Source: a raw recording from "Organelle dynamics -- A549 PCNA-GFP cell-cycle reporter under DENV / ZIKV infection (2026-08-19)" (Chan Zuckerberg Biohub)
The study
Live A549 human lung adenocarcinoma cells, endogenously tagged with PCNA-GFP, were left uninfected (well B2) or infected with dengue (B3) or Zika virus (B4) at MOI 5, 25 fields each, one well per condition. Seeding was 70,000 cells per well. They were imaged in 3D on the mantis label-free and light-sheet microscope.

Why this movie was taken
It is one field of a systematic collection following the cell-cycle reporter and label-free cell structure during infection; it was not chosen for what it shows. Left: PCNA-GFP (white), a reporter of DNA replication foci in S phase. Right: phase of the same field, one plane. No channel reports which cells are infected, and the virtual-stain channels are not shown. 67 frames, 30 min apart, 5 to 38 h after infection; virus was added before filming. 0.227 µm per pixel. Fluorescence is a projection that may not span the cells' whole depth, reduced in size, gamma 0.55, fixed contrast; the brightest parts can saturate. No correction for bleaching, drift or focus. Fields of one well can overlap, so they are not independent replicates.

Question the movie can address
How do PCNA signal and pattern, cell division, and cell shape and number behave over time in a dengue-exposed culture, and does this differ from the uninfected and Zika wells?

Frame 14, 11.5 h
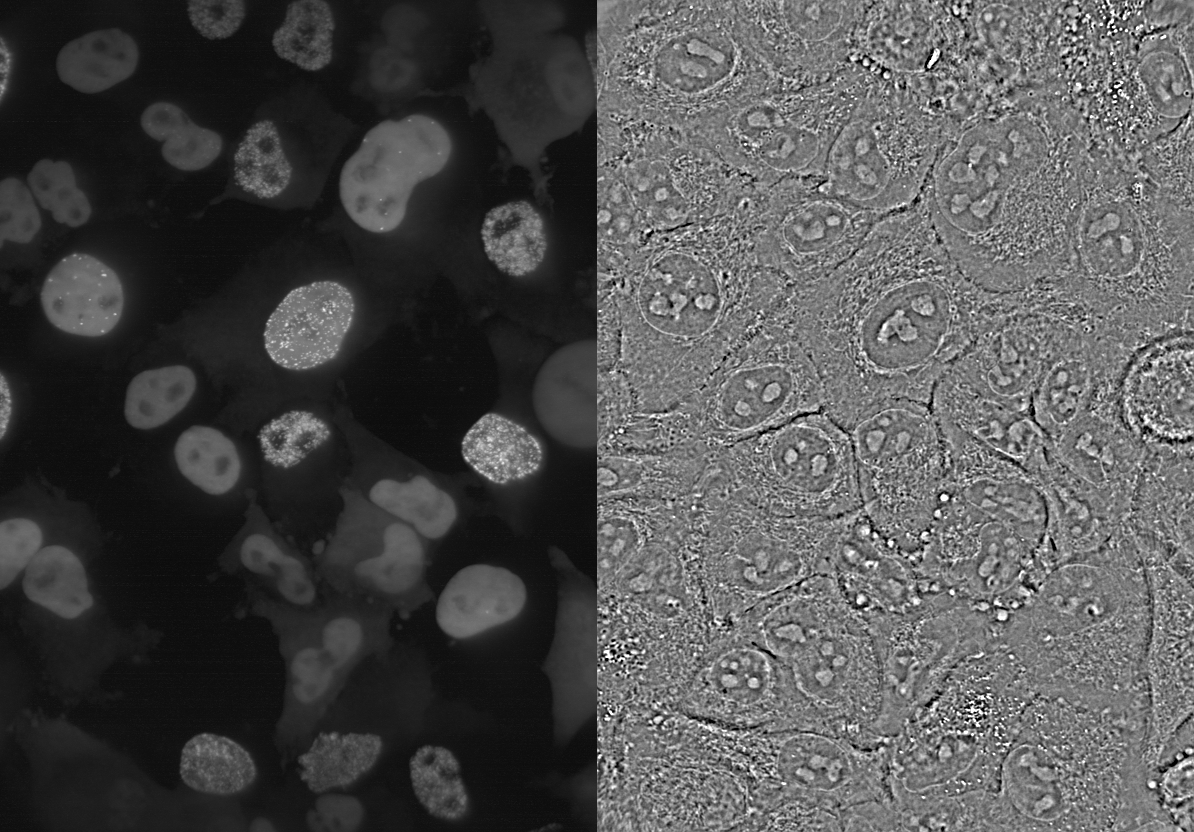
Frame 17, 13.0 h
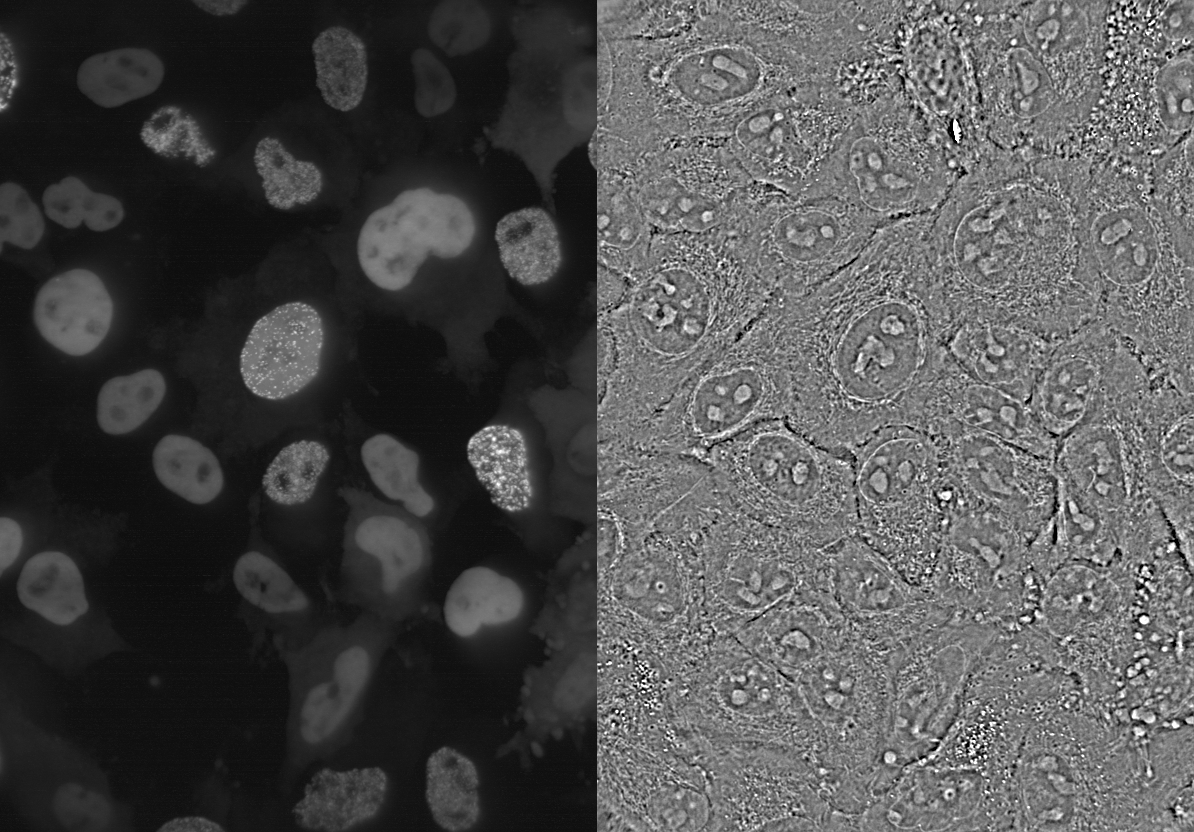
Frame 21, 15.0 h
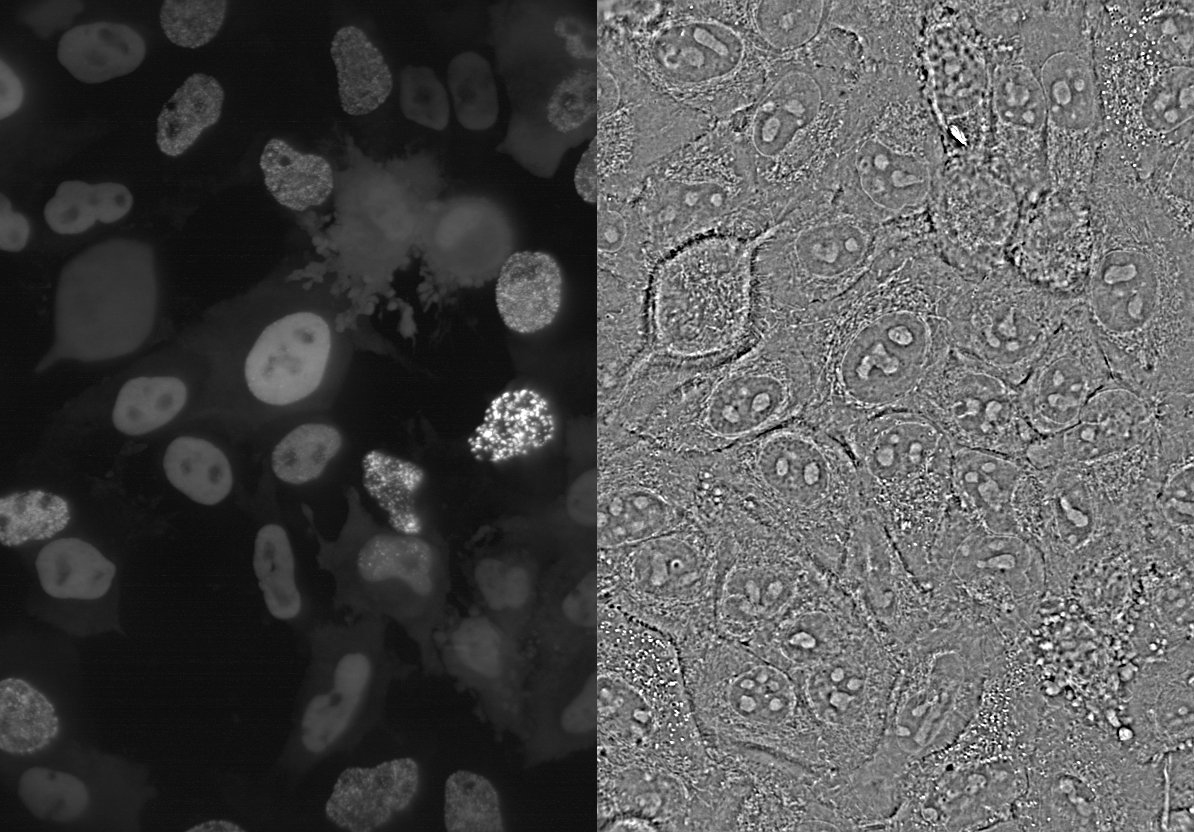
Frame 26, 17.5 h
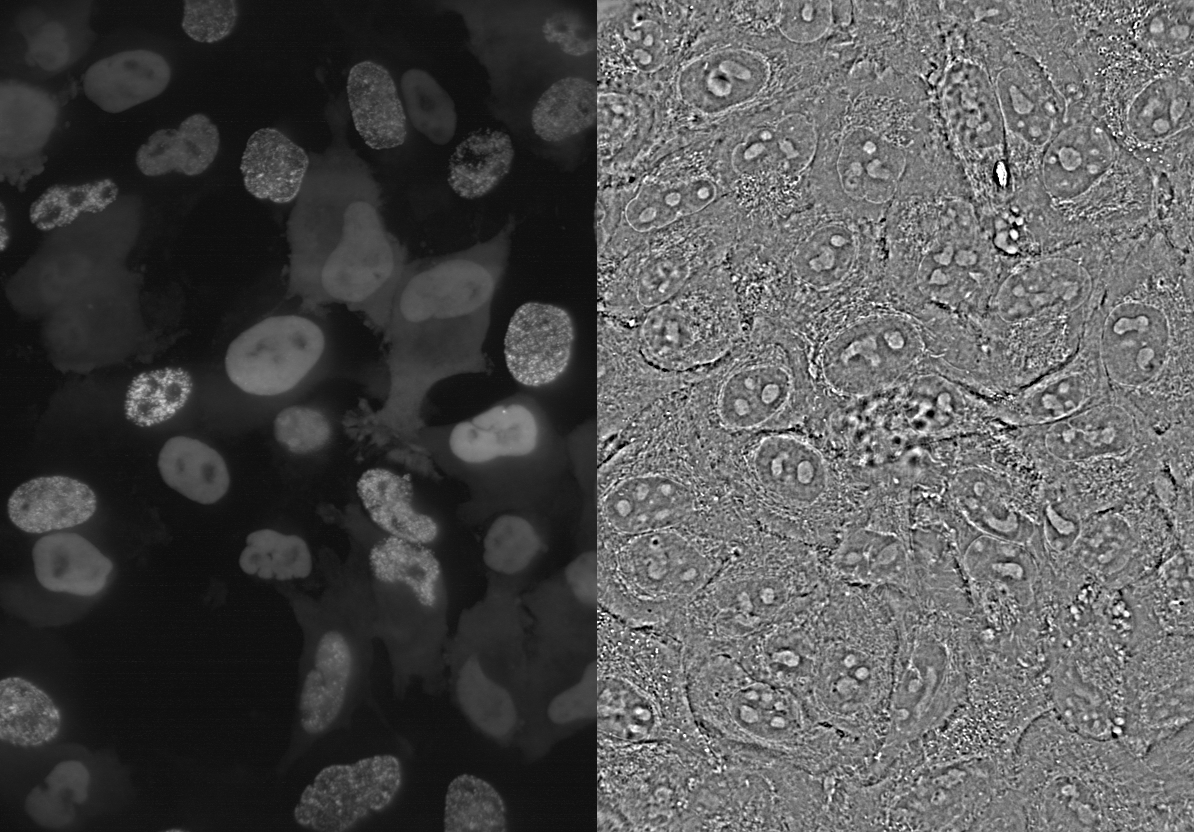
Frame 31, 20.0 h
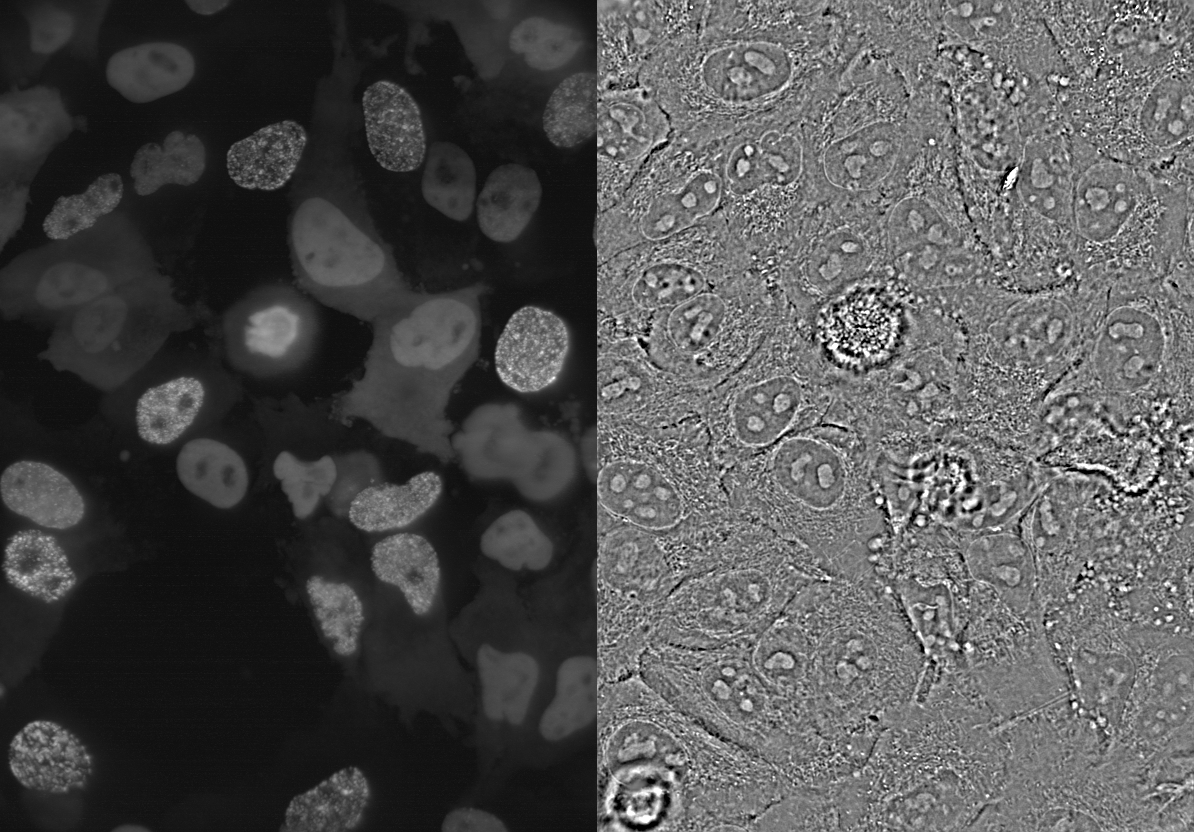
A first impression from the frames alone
Passing through coarse late-S foci seems to predict whether a cell can divide. Seen: nuclei that showed coarse PCNA spots and left S by about 21.5 h mostly went on to mitosis within about 2 to 4 h, including the bean, round and brightest late-S cells, and the lower-corner cell that rounded at 24 h. Followed nuclei that lost fine foci without that stage were not seen to divide. One exception, the top nucleus, had coarse spots to 25.5 h, left S at 26 h and was still undivided at 38 h. Inference: there may be two faults, one preventing completion of late S and a later one blocking G2 to M. The rule comes from a few cells in one field.

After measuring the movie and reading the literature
Finishing late DNA copying predicts division, as normal
In one dengue-exposed well, 24 of 28 nuclei that reached the normal last stage of DNA copying entered mitosis, and 0 of 24 that lost their copying spots earlier did (0 of 9 after strict exclusions); in uninfected cells 26 of 27 reached that stage.

The tests that would settle the cause could not be run: there is no infection marker, no EdU or DNA content, no CDK1 or cyclin B1 readout, only one well per condition, and scoring was not blind.

A dividing cell copies its DNA in a set order. PCNA forms many small foci, then a few large bright ones over late-replicating DNA; the foci vanish, G2 follows, and at mitosis PCNA spreads through the rounded cell.

I tracked nuclei, called S exits from PCNA granularity and read fates in both channels. In the main movie 7 of 8 coarse leavers entered mitosis 2-4.5 h later; the exception is the named top nucleus. None of 11 non-coarse leavers did. One that abruptly vanished was probably lysis. Across three dengue fields the counts are 24/28 against 0/24, and 7/10 against 0/19 among exits in the same time window. Five of the 24 are weak exits and many others died too soon to test; strict exclusions leave 0/9 against 24/27. So the association is real here, but the non-coarse evidence is smaller than it first looks.

In the uninfected well 26 of 27 exits were coarse, the exception cut by the image edge. Coarse foci are the normal end of S, already used that way (PMC5464964), and mitotic kinases switch on when foci disappear (PMC6039720). The predictive rule is therefore expected.

The unusual part is how often S ends without this stage in the dengue well. Among nuclei detected entering S, about 15 left without it and 2-4 reached it, against 8 reaching it and none leaving without it in control. The Zika field also shows non-coarse exits, so this is not specific to dengue; one intermediate Zika edge nucleus may have entered mitosis and is unresolved. Stress-response timing in A549 fits (PMC10653888), but its translation arrest was dengue-only, so that link is conjecture.

The proposed second fault rests on 4 of 28 coarse leavers, two undivided for more than 10 h and two that died. Dividing dengue cells showed no G2 delay. One stress meeting cells at different positions explains both outcomes as well as two faults do.

Could the imaging produce this? The projection may not span whole nuclei, and gamma and crowding could blur foci. Against that, coarse foci remain visible in dim and late nuclei, and few pixels saturate. The raw volumes were not available to check. Denser culture in the dengue well is not excluded.

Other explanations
1. Clock time only: coarse leavers are earlier, but the split holds within f26-50 (7/10 vs 0/19). About 10% as the whole story.

2. Cell-to-cell infection differences (coarse leavers uninfected or late-infected): compatible with the best explanation, untestable without a reporter. About 50% that it contributes.

3. Competing death: most non-coarse leavers in the main movie died, several within 1-4 h. It cannot explain nuclei that stayed intact 6-17 h undivided (main exits f37, f44, f54; 0119 exits f34, f32, f36; 0041 exit f35, track 4). About 15% as the whole story.

4. Focus, projection or dimness hiding coarse foci: the ratio is self-normalised and dim or late nuclei still show them (0119 exit f12; main f41-42; 0041 exit f62), but the projection may not span the cells. About 7%.

5. Integrated stress response or translation arrest as mechanism: timing fits A549 (PMC10653888), but that paper finds no arrest with Zika, while the Zika field also has non-coarse exits. Untested; about 25%.

6. Density or well effect: cannot be excluded with one well each. About 12%.

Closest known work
Nearest: PMC5464964 (opened). Endogenous PCNA reporter; foci grow through S, granularity peaks at the end of S and is used to call S/G2; mitosis is read from PCNA redistribution. Same: coarse stage as end of S before G2 and mitosis. Differs: uninfected cells.

PMC6039720 (opened): PLK1/CDK1 activation appears when PCNA foci disappear; under perturbed replication some cells keep dim foci without PLK1 activity and others arrest or enter mitosis prematurely. Same: completion of S gates mitosis. Differs: no virus.

PMC10653888 (opened): DENV4 and ZIKV in A549, p-eIF2a after 12 h peaking at 24 h, translation arrest with DENV4 only. Same cell line and timing; no cell-cycle result in the passages read.

PMC9093132 (opened): ZIKV in neural progenitors causes DNA damage and unscheduled mitotic entry. Differs: here non-coarse cells were not seen to enter mitosis.

PMC9937006 (abstract only): coronavirus S-phase arrest through pol delta. PMC3887112 (abstract only): parvovirus blocks mitotic entry by depleting cyclin B1. Different viruses.

Left as new: only the single-cell, non-coarse S exit in a dengue-exposed (and one Zika-exposed) A549 culture.

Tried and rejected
Right round nucleus (main exit f52) as a non-coarse cell dividing: rejected as probable lysis. Clock time as sole cause: split remains in f26-50. Missed short coarse stage: unlikely. General G2 delay: not seen; dividing dengue cells were slightly faster. A possible Zika counterexample was NOT resolved: an edge-cut nucleus (exit f33, granularity 0.20, ratio 2.18, so intermediate) dims at +2 to +3 in a way that could be mitosis. Two coarse 0119 tracks that broke before exit appear to disperse PCNA later and would add to the rule, but were not counted; another broken one was unresolved. Debris, edge objects, swaps and a dying edge cell (0119 f27) were dropped by eye after viewing fates, so selection is possible; main edge exit f19 and 0041 edge exit f31 were left out, and 0041 exit f62 was too late to score.

